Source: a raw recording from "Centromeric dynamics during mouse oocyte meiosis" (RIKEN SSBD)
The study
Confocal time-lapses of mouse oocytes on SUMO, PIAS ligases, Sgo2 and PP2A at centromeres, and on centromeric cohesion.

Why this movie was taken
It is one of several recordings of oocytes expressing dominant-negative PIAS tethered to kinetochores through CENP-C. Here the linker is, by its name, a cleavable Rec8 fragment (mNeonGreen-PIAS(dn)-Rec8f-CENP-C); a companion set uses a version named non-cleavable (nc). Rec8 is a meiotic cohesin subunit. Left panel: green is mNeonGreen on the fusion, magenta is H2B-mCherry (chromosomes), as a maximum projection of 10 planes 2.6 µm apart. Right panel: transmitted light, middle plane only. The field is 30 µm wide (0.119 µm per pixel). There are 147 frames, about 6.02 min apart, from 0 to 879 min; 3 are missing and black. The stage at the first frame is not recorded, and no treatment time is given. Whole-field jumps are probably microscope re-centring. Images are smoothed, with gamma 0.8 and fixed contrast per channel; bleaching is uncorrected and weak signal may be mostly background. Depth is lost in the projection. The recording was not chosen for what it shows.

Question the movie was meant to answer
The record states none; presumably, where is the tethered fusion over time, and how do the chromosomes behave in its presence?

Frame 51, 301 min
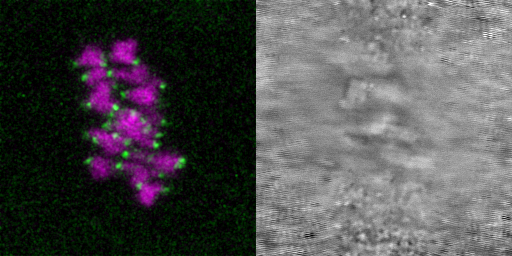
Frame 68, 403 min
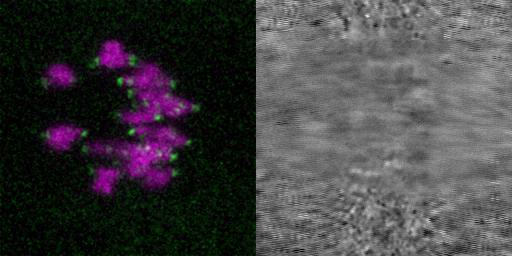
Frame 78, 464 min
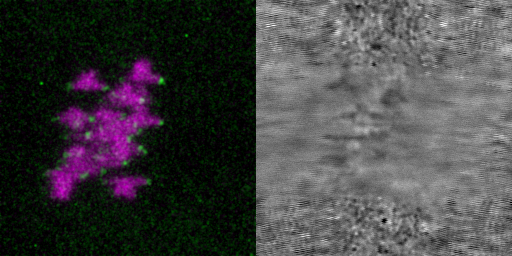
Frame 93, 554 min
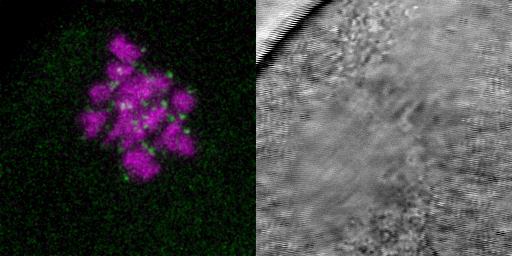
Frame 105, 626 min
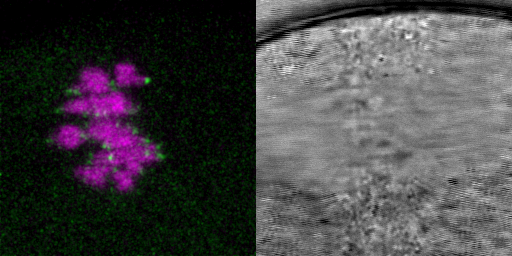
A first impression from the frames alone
Alignment is repeatedly lost and recovered for hours, with no anaphase. Seen: bivalents congress by about 301 min. Two stray toward one pole at 397-421 min and rejoin by about 464 min. Others jut out and return around 626-716 min, and one stands clear at 861-879 min. Homologs do not visibly part over 13 h after nucleolar loss. Notes: three siblings with this fusion and two with the non-cleavable form reached anaphase about 6-8 h after nucleolar loss. Inference: attachments or polar forces are persistently unstable, and the checkpoint probably stays on. A cell-specific difference such as fusion dose or oocyte quality must explain why this oocyte differs.

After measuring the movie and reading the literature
One egg cell never divides despite aligned chromosomes
In one of six mouse egg cells viewed, the chromosomes did not separate for over 13 hours even though they became about as well lined up as in the five that divided, so visible wandering alone does not explain the arrest, and its cause was not tested.

First, what cannot be said: no attachment, checkpoint or DNA-damage readout exists in these movies, nor an unmanipulated control, so the cause of this arrest is untested. The one available test of my preferred cause, chromatin around the nucleolus, did not separate this oocyte from its siblings.

What is seen: mouse oocytes line up paired chromosomes (bivalents), then separate homologues hours after the nucleus breaks down. In this oocyte the nucleolus disappears at 72 min and homologues have not separated at 879 min, 13.4 h later. All five other oocytes opened separate at about 367-518 min, roughly 6-8 h after nucleolar loss. The arrest is real, in one of six.

The alignment story needs correcting. One clear relapse occurs: at 379-458 min two bivalents travel along the presumed spindle axis and return, with short-axis spread rising from 2.14 to 3.21 µm (peak 4.06). From about 560 min there is no detached mass in 52 of 52 measured frames, and median spread falls to 1.84 µm at 722-879 min. Later 'losses' are bivalents jutting from a compact plate, with a slight loosening at the very end. Projection could hide strays in depth or flatter a tilted plate; it could not produce 13 h without anaphase.

This weakens the causal reading without refuting it. L23 also strays at frames 62-70, yet separates at frame 77. Sibling plates before anaphase had medians of 2.14-4.09 µm, though their minima (1.56 and 1.69 µm in two) overlap this oocyte's 1.67. Published work cited in PMC5665484 finds several misaligned bivalents do not alter meiosis I timing; another abstract stresses that one bivalent can hold the checkpoint (PMC3220673). Focus span is at the low end of the set, so reduced stretch is possible. Fusion brightness over noise is within the siblings' range (34.9 against 24.7-37.5), a crude measure.

By eye, early chromatin was diffuse with scattered bright spots, and nucleolar loss was the latest of six. This resembles, but does not establish, the 'non-surrounded nucleolus' state, which extrudes fewer polar bodies (PMC8082495). DNA damage can also arrest meiosis I with attachments intact (PMC5665484). An oocyte-quality or damage block is my best account (about 50%); unstable attachments about 25%.

The source paper was not found. One oocyte says little about PIAS or SUMO. Next: Mps1 inhibition, Mad2, securin and gammaH2AX, 3D tracking, and chromatin class scored before injection.

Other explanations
(a) Persistent unstable attachments keep the checkpoint on (first reader): about 25%; untested. For: a real excursion at 379-458 min; slight loosening in the last frames; foci span across the plate 6.5-7.1 µm, at or below the siblings' 6.8-9.9 µm, so reduced bivalent stretch is not excluded. Against: compact plate for hours; 1 sibling strays and divides; Lane 2012, as cited in PMC5665484, finds several misaligned bivalents do not change MI timing. PMC3220673 (abstract) argues the other way: one bivalent can inhibit cyclin B1 degradation.
(b) Dose of the PIAS(dn) fusion: about 10%. Focus signal over background noise 34.9 against 24.7-37.5 in five siblings: not an outlier, but third highest of six. Crude proxy: clipped, smoothed display, most saturated pixels of the six (71 against 33-52), soluble dose unmeasured.
(c) Separase, cohesin or decatenation failure with APC/C active: about 10%. Against: no anaphase attempt or cytokinesis seen. Not excluded.
(d) Projection or drift: under 5% for arrest and the early strays; may explain part of the late jut-outs and part of the late tightening.
(e) Phototoxicity belongs to the best family; 3 of 3 opened siblings of the same recording date (L54, mut_L5, mut_L6) divided, so imaging alone is not sufficient.

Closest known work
Nearest opened: PMC5665484. DNA damage arrests mouse oocytes in MI through the SAC with k-fibres, tension and morphology intact; it cites Lane 2012 that several misaligned bivalents do not change MI timing. Same: MI arrest with a compact plate. Different: damage induced and SAC measured there; neither is known here. What is left as new: one unexplained arrested oocyte carrying PIAS(dn), with one relapse of alignment; no new mechanism.
PMC8082495 (opened): NSN oocytes have lower GVBD and first polar body rates and more gammaH2AX. Same: late GVBD, no polar body seen. Different: population rates; NSN only suspected here.
PMC10380668 (opened): review of NSN/SN chromatin; background.
Not opened, abstracts only: PMC4659839, PMC4667640 (DNA-damage MI arrest via SAC); PMC3898714, PMC3220673 (oocyte SAC, with differing emphasis on misaligned bivalents); PMC5222697 (PIAS/SUMO in C. elegans congression); PMC11496499 (Aurora-B SUMO-site mutation and alignment in mouse oocytes).

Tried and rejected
Perinucleolar rim index around a fitted nucleolus: failed to separate this oocyte from siblings; some fits were poor. Raw green comparison between movies: invalid because contrast is set per movie; replaced by a crude signal/noise ratio. Detached-object counts as a stray rate: rejected, face-on and congressing plates count as detached. Foci span as tension: plate-level and projection-dependent; it shows no homologue separation but cannot show normal tension, and is at the low end of the set.

